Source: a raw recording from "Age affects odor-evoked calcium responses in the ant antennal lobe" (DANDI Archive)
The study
The authors image calcium in the antennal lobe of living clonal raider ants (Ooceraea biroi) to ask whether odour coding differs between young, nurse-like workers (about two weeks old) and older, forager-like workers (about two months old).

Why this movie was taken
It is one of many recordings, across ants of both ages, with five general odorants, two alarm pheromones or paraffin oil solvent; odours were at 3% or 48%. This 60-day-old worker (ant 5, 10 January 2023) received 48% ethylpyrazine, a general odorant, triggered from 2.4 to 7.4 s. GCaMP6s (ObirOrco-QF2, 15xQUAS-GCaMP6s) reports calcium in Orco-positive olfactory sensory axons in the glomeruli. Two-photon, right antennal lobe; up is lateral, right anterior, but the picture may be rotated or mirrored. Top row: mean of 4 planes 25-70 µm deep; bottom: 85-130 µm. Left: fluorescence, contrast set per row. Right: change from the first 3 volumes (dark grey none, brighter a rise, black a fall). 40 frames, 1.21 s apart, 0-47.18 s; pixel 0.385 µm. Only 8 of 33 planes are used, so some glomeruli are missed. Planes are aligned in x and y only; depth shifts can cause flicker or mottling, and bleaching slow dimming. The recording was not chosen for what it shows and may be uneventful.

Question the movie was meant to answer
Does calcium in the antennal lobe change around the odour period, and if so where, when and for how long?

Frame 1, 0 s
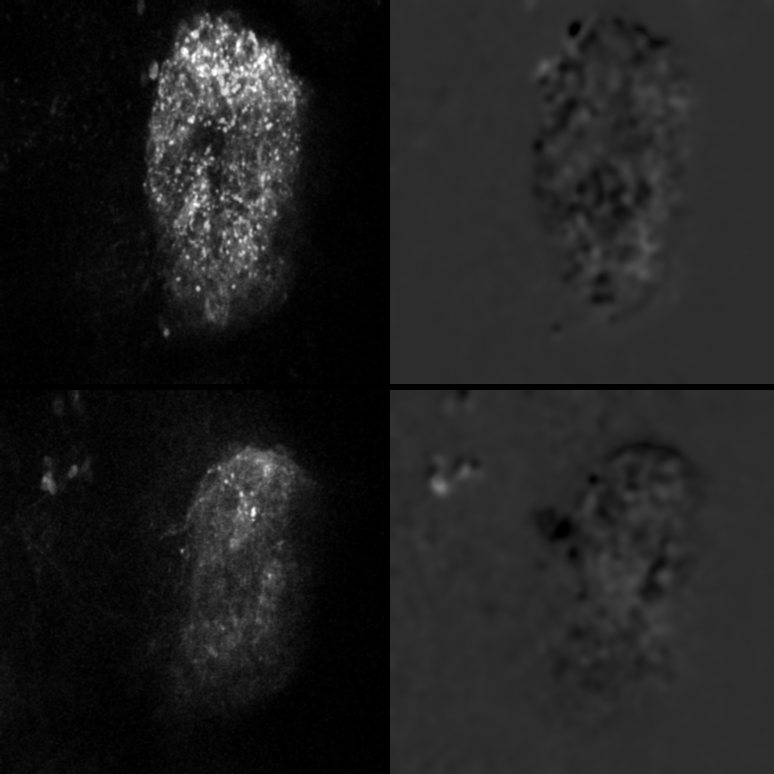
The antennal lobe of this 60-day-old worker is at rest, with about two seconds to go before the odour is triggered. GCaMP6s sits in the axons of Orco-positive olfactory sensory neurons, which run from the antenna and end in glomeruli, where they pass their signals to projection neurons and local interneurons. In ants, as in other insects, neurons sharing a receptor are thought to converge on the same glomerulus, so an odour should appear as calcium entering the terminals of a particular subset of the roughly 500 glomeruli. Ethylpyrazine will test which of these its receptors drive, and for how long.

Resting fluorescence already outlines the lobe. The superficial planes are packed with bright puncta, probably axon varicosities and terminals, densest at the presumed lateral end. The deeper planes are dimmer, partly because light scatters in tissue. A few bright bodies lie outside the deep lobe; they may be labelled cells, but their identity is uncertain.

No glomerulus stands out as active. The change map shows only fine light and dark mottling, plus a dark patch at the deep lobe's edge and brightening in the outlying bodies. Since this volume belongs to its own baseline, these differences more likely reflect small depth shifts than calcium signals.

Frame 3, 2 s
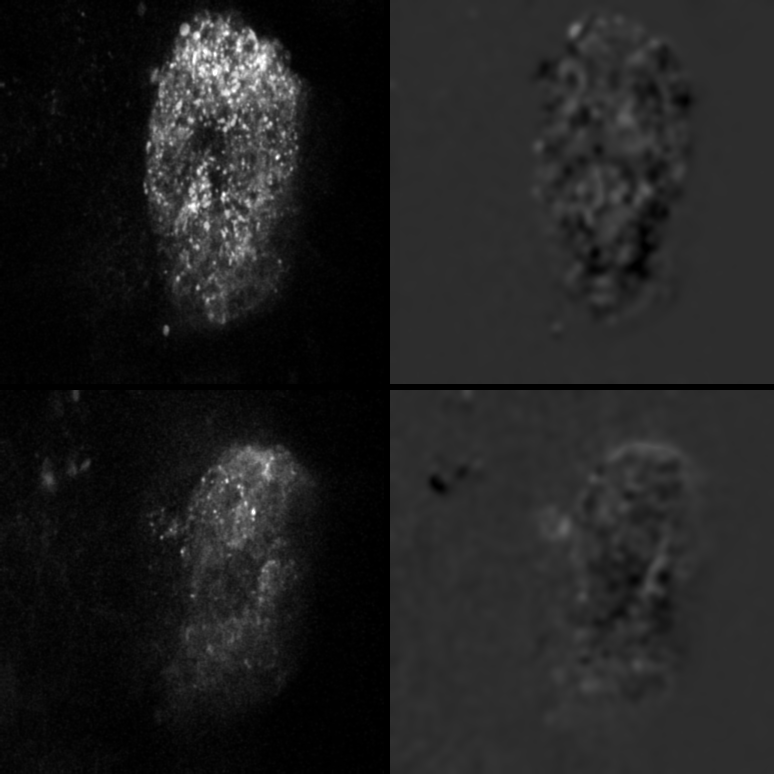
The sensory axons still show no recognisable odour response as the baseline ends and ethylpyrazine is triggered. This volume falls almost exactly at the trigger. The odour must still reach the antenna, open receptor channels and drive spikes into the terminals before GCaMP6s can brighten, so little response is expected yet.

What changes looks like tissue moving through the imaging planes. The outlying bodies fade while puncta appear beside the deep lobe and its presumed lateral rim brightens. In the superficial planes, dark patches now line the presumed anterior-medial flank, where the first volume was slightly brighter. Opposite changes in neighbouring structures, inside and outside the lobe, fit a small depth shift better than calcium entering particular glomeruli. The reversal of sign is partly arithmetic, because all three volumes make up the baseline.

A convincing response will need to fill a glomerulus-sized area and persist beyond this mottling.

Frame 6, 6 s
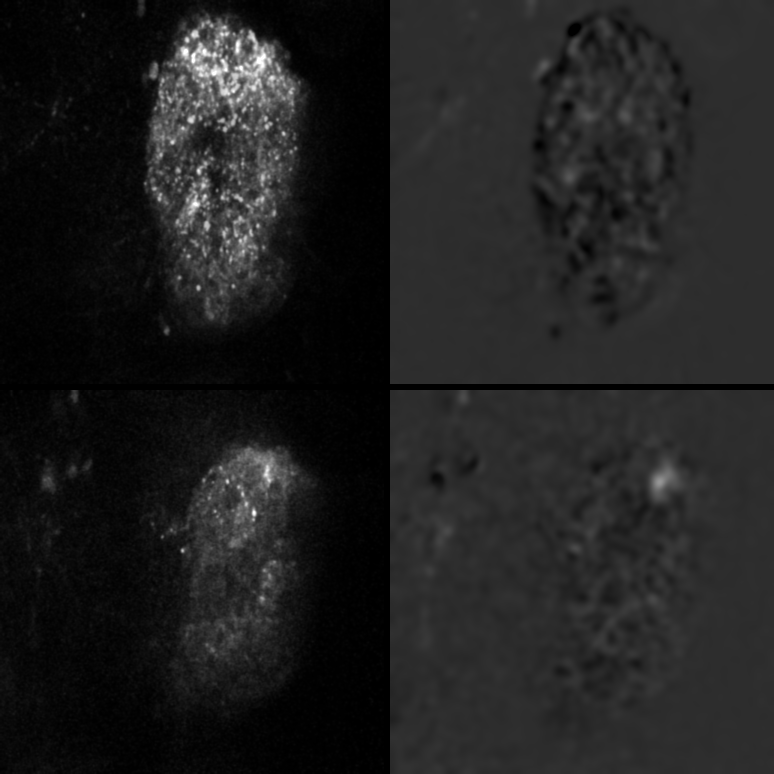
A small group of sensory axon terminals in the deep lobe now appears to be taking up calcium, the first plausible response to ethylpyrazine. GCaMP6s brightens in one compact, roughly glomerulus-sized patch at the presumed lateral-anterior end. The patch is absent in the 4 and 5 s volumes and present at 6 s, about 3.6 s after the trigger. That lag probably combines odour travel to the antenna with the build-up of spikes and the indicator's slow rise. Such a restricted signal would fit one or a few glomeruli whose receptors bind this odour, while the rest of the imaged lobe stays unresponsive.

The superficial axons show no matching rise. Their presumed anterior-medial flank darkens strongly at 4 s, then largely recovers, as expected from brief tissue movement rather than inhibition. Faint fibres outside the lobe also appear at 6 s, so some depth shift continues. The deep patch therefore still has to persist to count as a response.

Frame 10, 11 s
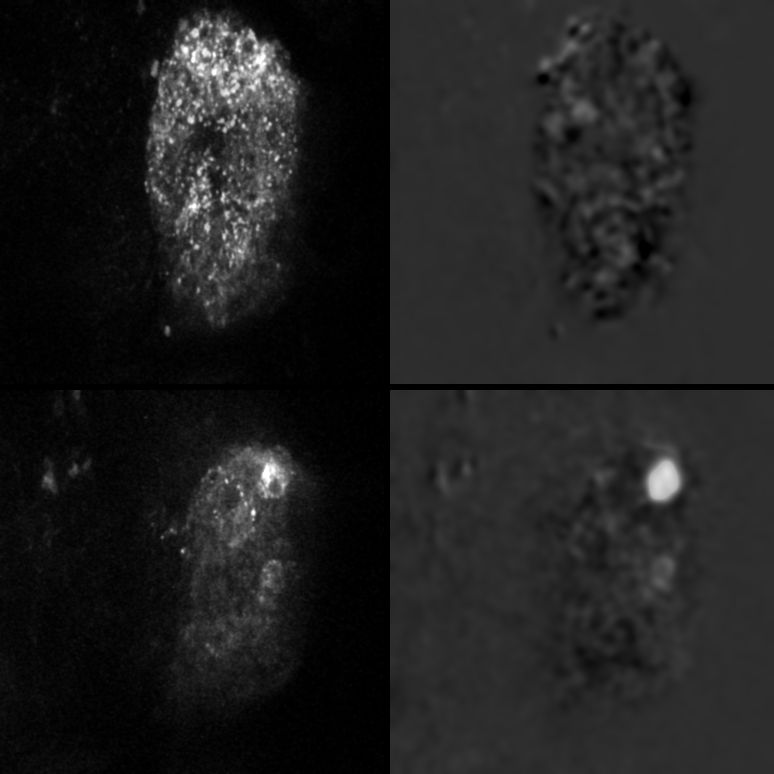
The axons of one deep glomerulus are now responding strongly, so the patch at 6 s was a real calcium signal. GCaMP6s at the same lateral-anterior site climbs from roughly 30% above baseline at 6 s to 80% at 8 s and almost 120% at 11 s, with sharp edges, unlike the shifting mottling elsewhere. In the fluorescence, the glomerulus now shows a bright rim around a darker core. Both brighten about twofold, so the ring probably shows where the sensory axons are densest rather than where alone they are active.

More than half of this rise comes after the trigger ended at 7.4 s. If the odour reached the antenna as late as the first response suggests, a 5 s pulse would still be arriving until about 11 s. Calcium still entering the terminals at this point therefore need not mean that the neurons outlast their stimulus.

A second, ring-like glomerulus farther medially along the anterior side emerges weakly from about 8 s and is clearer by 11 s. Its receptors may be less sensitive to ethylpyrazine. A faint superficial patch on the posterior side recurs from 7 s, but barely exceeds the mottling. Most of the imaged lobe remains unresponsive.

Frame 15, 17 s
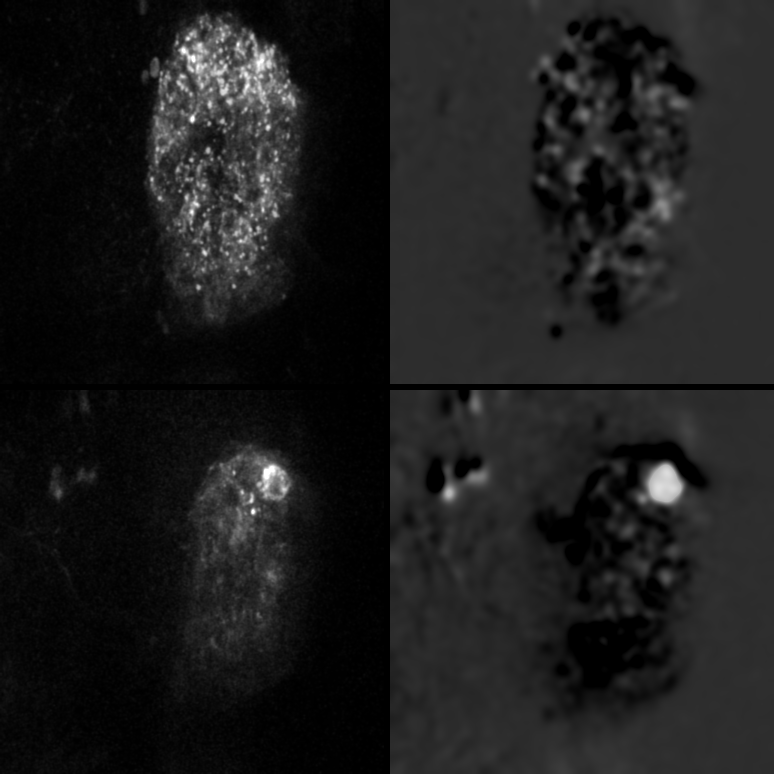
The main glomerulus is still gaining calcium at 16 s, almost 9 s after the odour trigger ended. Its GCaMP6s signal climbs slowly from about 126% above baseline at 12 s to 143% at 16 s. Indicator decay cannot make a signal grow, so the axons are probably still firing, driven by lingering ethylpyrazine or by receptor neurons that shut off slowly. In Drosophila, some odorants keep a receptor neuron firing for minutes after a half-second pulse (PMC4735300). The second, medial glomerulus also holds its weaker ring-like rise from 12 to 16 s, which confirms it as a response. The posterior superficial patch keeps recurring at the same place, so a weak response there is possible.

At 17 s the brain appears to shift abruptly in depth. Puncta rearrange at both levels, the deep rim and medial lobe darken, and the outlying bodies split into bright and dark halves, which neuronal inhibition would not produce. The main glomerulus survives as a rounder ring, probably cut at another level. The second largely disappears, but this cannot be read as its response ending.

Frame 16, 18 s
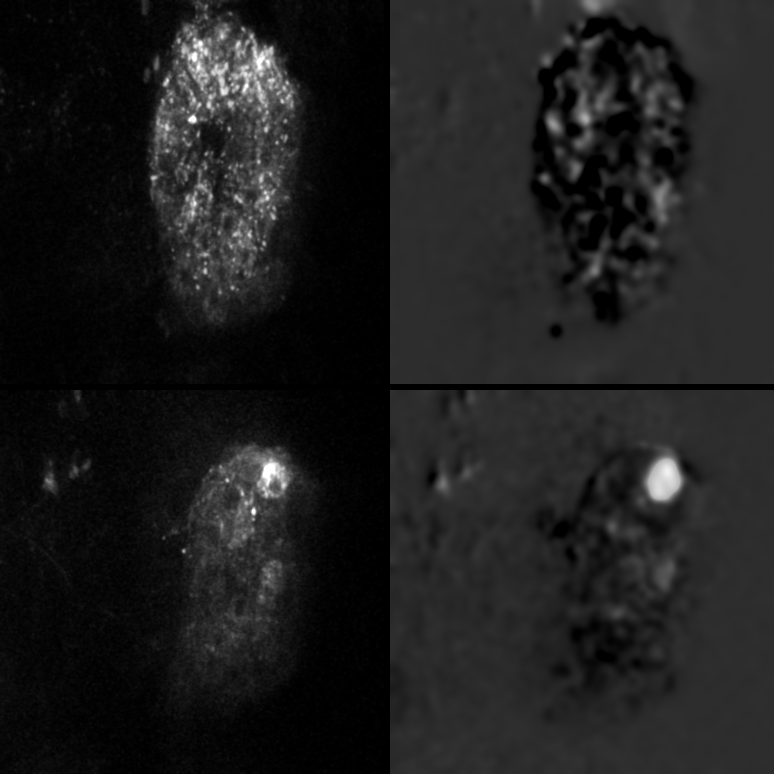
The second glomerulus is still carrying calcium: its terminals reappear at 18 s as a weak, oval rise medial to the main one, just as the deep lobe returns towards its earlier plane. Its near-disappearance at 17 s was therefore displacement, not the end of its response. The broad darkening of the deep rim and medial lobe largely clears within one volume, and the outlying bodies lose much of their split bright and dark pattern, a reversal that fits brain movement better than inhibition ending.

The main glomerulus remains strongly loaded almost 11 s after the trigger ended. Its outline changes from round to slightly elongated, probably because it is cut at a different level. Lingering odour or continued firing remains the likeliest reason for such persistence.

The superficial axons have not settled. Their puncta look more streaked and the lobe edge darkens while tissue just beyond its lateral end brightens, so the possible weak posterior response cannot be judged here.

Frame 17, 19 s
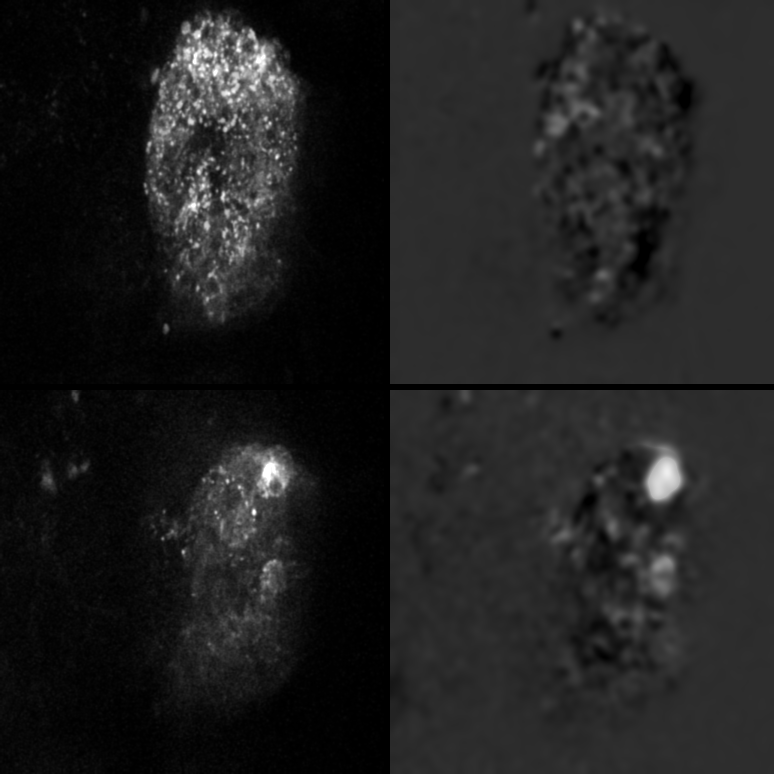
The two responding glomeruli still hold raised calcium about 12 s after the odour trigger ended, and the brain has largely settled after its lurch. In the superficial axons, the intense light and dark mottling of 18 s collapses within one volume and round puncta replace the streaks, far too fast and widespread a reversal for GCaMP6s decay. A dark strip remains on the anterior-medial flank, where movement also caused darkening at 4 s, so the original depth is probably not fully restored.

The second deep glomerulus is brighter and more ring-like than at 18 s. It probably returned to a better plane, since renewed calcium entry this late would be unexpected. The main glomerulus stays about 135% above baseline, close to its level before the lurch, so its axons have not begun to clear their calcium.

The weak superficial patch on the posterior side stands out again as the mottling fades. Its return favours a small real response, but it is still only slightly above the background variation.

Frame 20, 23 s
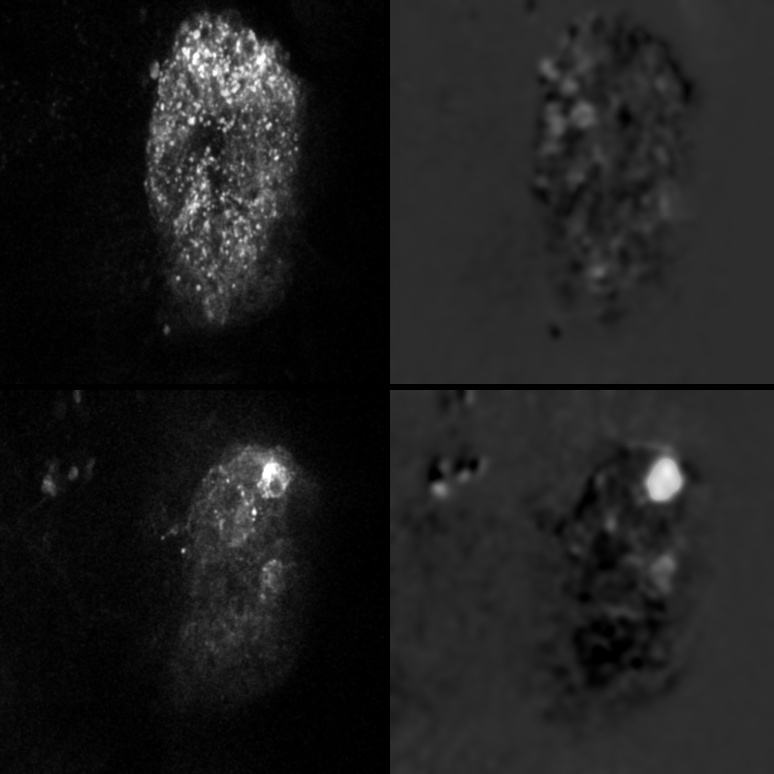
The main glomerulus still holds high calcium almost 16 s after the odour trigger ended, level at about 140-146% above baseline since 21 s. GCaMP6s decay alone becomes a still less likely explanation, so lingering ethylpyrazine or continued receptor-neuron firing probably sustains it.

The second, medial glomerulus may be starting to clear its calcium. Its ring-like rise holds at 21 s, then looks weaker at 22 and 23 s. At 23 s, however, the whole medial part of the deep lobe darkens and the outlying bodies again split into bright and dark halves, so renewed brain movement could explain much of the loss. Later volumes must show whether it recovers, as it did after 17 s.

The superficial axons settle, and the dark anterior-medial strip largely clears by 22 s, supporting displacement rather than inhibition. The posterior patch persists as a few small rounded spots, consistent with weak responses but still close to the mottling.

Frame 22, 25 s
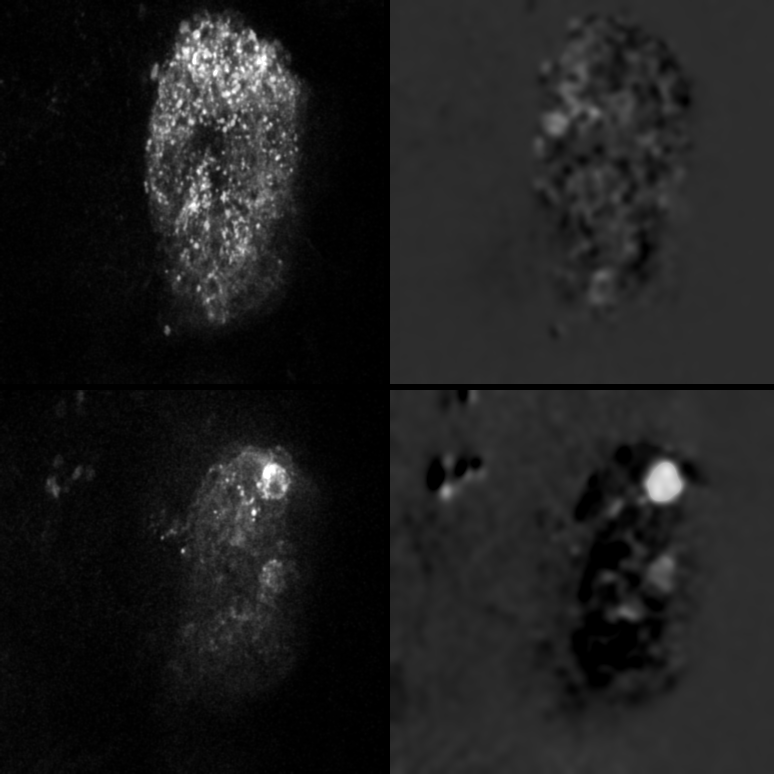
The second glomerulus is still loaded with calcium, so its fading at 22-23 s was mostly displacement, not the start of clearance as I suggested. Its ring-like rise is clearly stronger at 24 s, just as the medial darkening eases, then weakens again at 25 s as the deep lobe darkens more widely than before.

That darkening spreads from the medial part to the lateral and posterior rim within one volume, while the outlying bodies also darken. Local interneurons could in principle suppress calcium in axon terminals, but inhibition would not explain the bodies outside the lobe, so another depth shift is likelier.

The main glomerulus stays bright through both volumes, about 18 s after the trigger ended. It remains some 135% above baseline against a darkening surround, which makes a sustained calcium load hard to doubt.

On the posterior side of the superficial axons, the several spots give way to one small rounded patch, still a tentative response.

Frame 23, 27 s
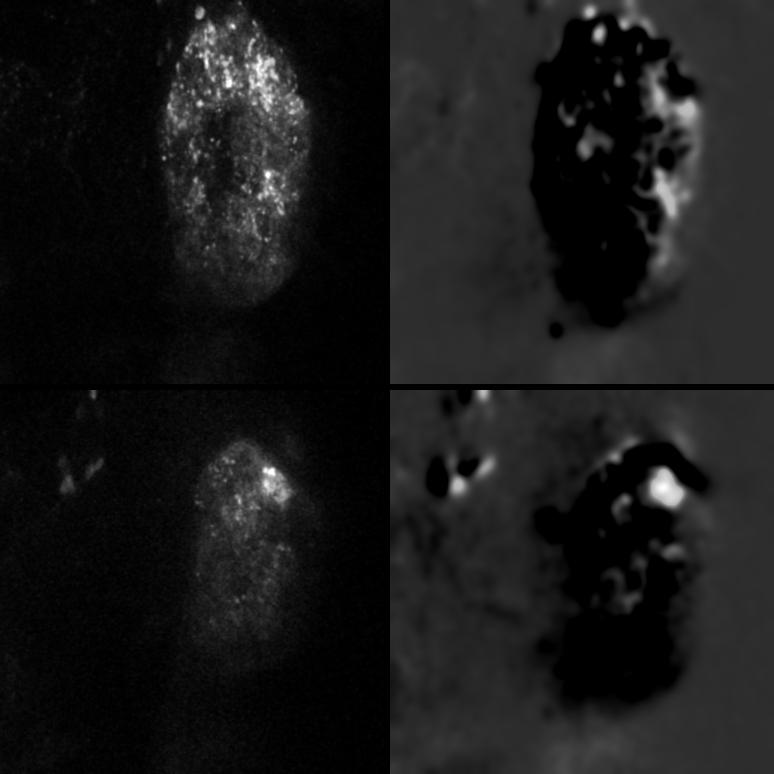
The whole antennal lobe appears to move abruptly, in the largest displacement so far, while the main glomerulus still carries high calcium about 19 s after the odour trigger ended. Within one volume, most of the superficial axons darken and a bright strip appears along their anterior flank. The lobe's outline shifts anteriorly, its puncta rearrange and its dark core widens, so a different section of tissue is probably being sampled. Inhibition of the axons would not reshape the lobe or the bodies outside it, which also change form. A muscle contraction or other body movement probably pushed the brain, although its source is not visible.

The main glomerulus loses its ring and becomes an irregular bright cluster, as expected if it is cut nearer an edge. The second glomerulus nearly vanishes, and the weak posterior superficial patch is lost, but neither loss can be read as calcium clearance until the brain settles.

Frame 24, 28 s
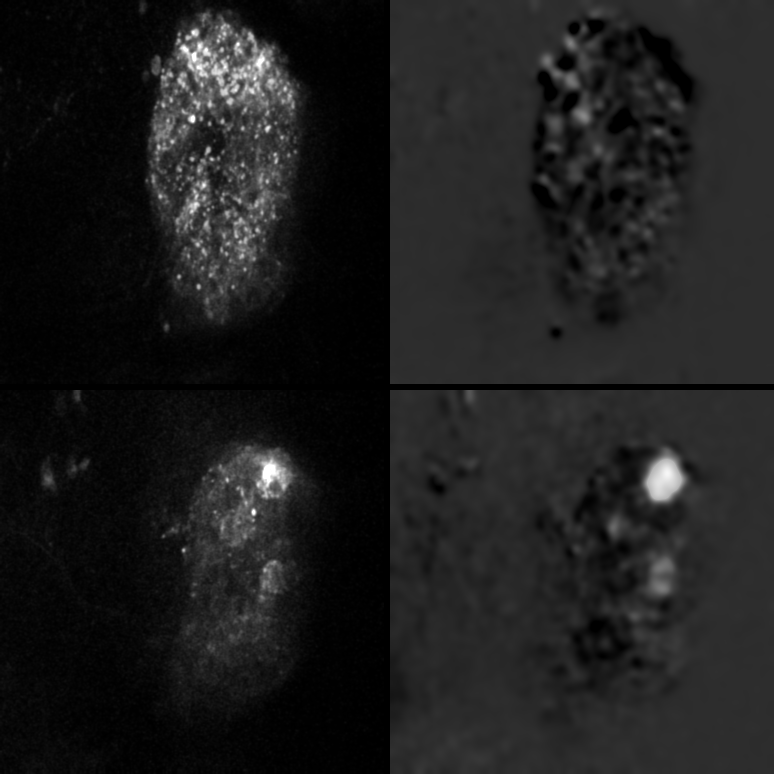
Both responding glomeruli still hold raised calcium about 20 s after the odour trigger ended, now that the brain has sprung back from its largest displacement. The second glomerulus reappears as a clear oval rise, its terminals again visible in the fluorescence, so its near-loss at 27 s was movement rather than clearance. The main one regains a compact, sharply bounded shape and returns to nearly 150% above baseline, its level before the displacement. It looks more filled than ring-like, probably because it is cut at a slightly different depth.

Recovery takes a single volume: the superficial axons regain dense round puncta, and their broad darkening breaks up into mottling. Synaptic inhibition would not restore the lobe's shape this way. Dark patches on the superficial lobe's posterior and lateral-anterior edges, and in the medial deep lobe, suggest that the original depth is not fully restored. The possible posterior superficial response cannot be separated from this mottling.

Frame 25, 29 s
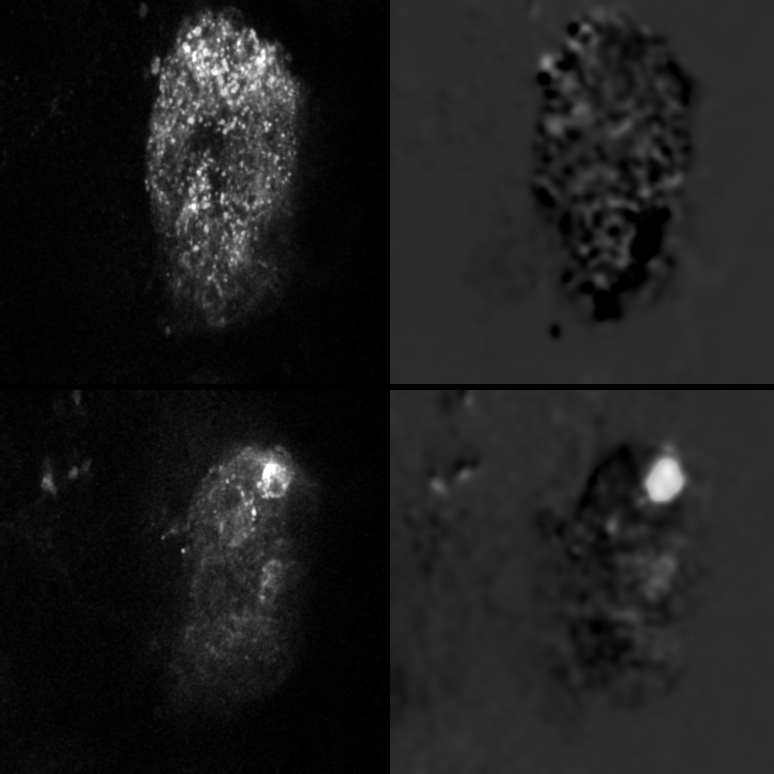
The brain is still shifting through the imaging planes, while both glomeruli keep a calcium load nearly 22 s after the odour trigger ended. The superficial axons darken abruptly along the anterior-medial flank and medial tip, the flank that also darkened at 4, 18 and 19 s. At the same time, the dark patches on the posterior and lateral-anterior edges shrink. Such a trade between opposite sides within one volume suggests that the lobe is tilting or changing depth. Local inhibition could darken one flank, but would not also explain the outlying bodies turning from dark to bright.

The main glomerulus stays about 145% above baseline and regains its bright rim around a darker core, so it is probably cut closer to its middle again. The second glomerulus gives a weaker, more diffuse rise, yet its terminals now form an elongated ring in the fluorescence. This change of shape favours a different section over calcium clearance, although some real decline could be mixed in. No superficial response can be separated from the mottling.

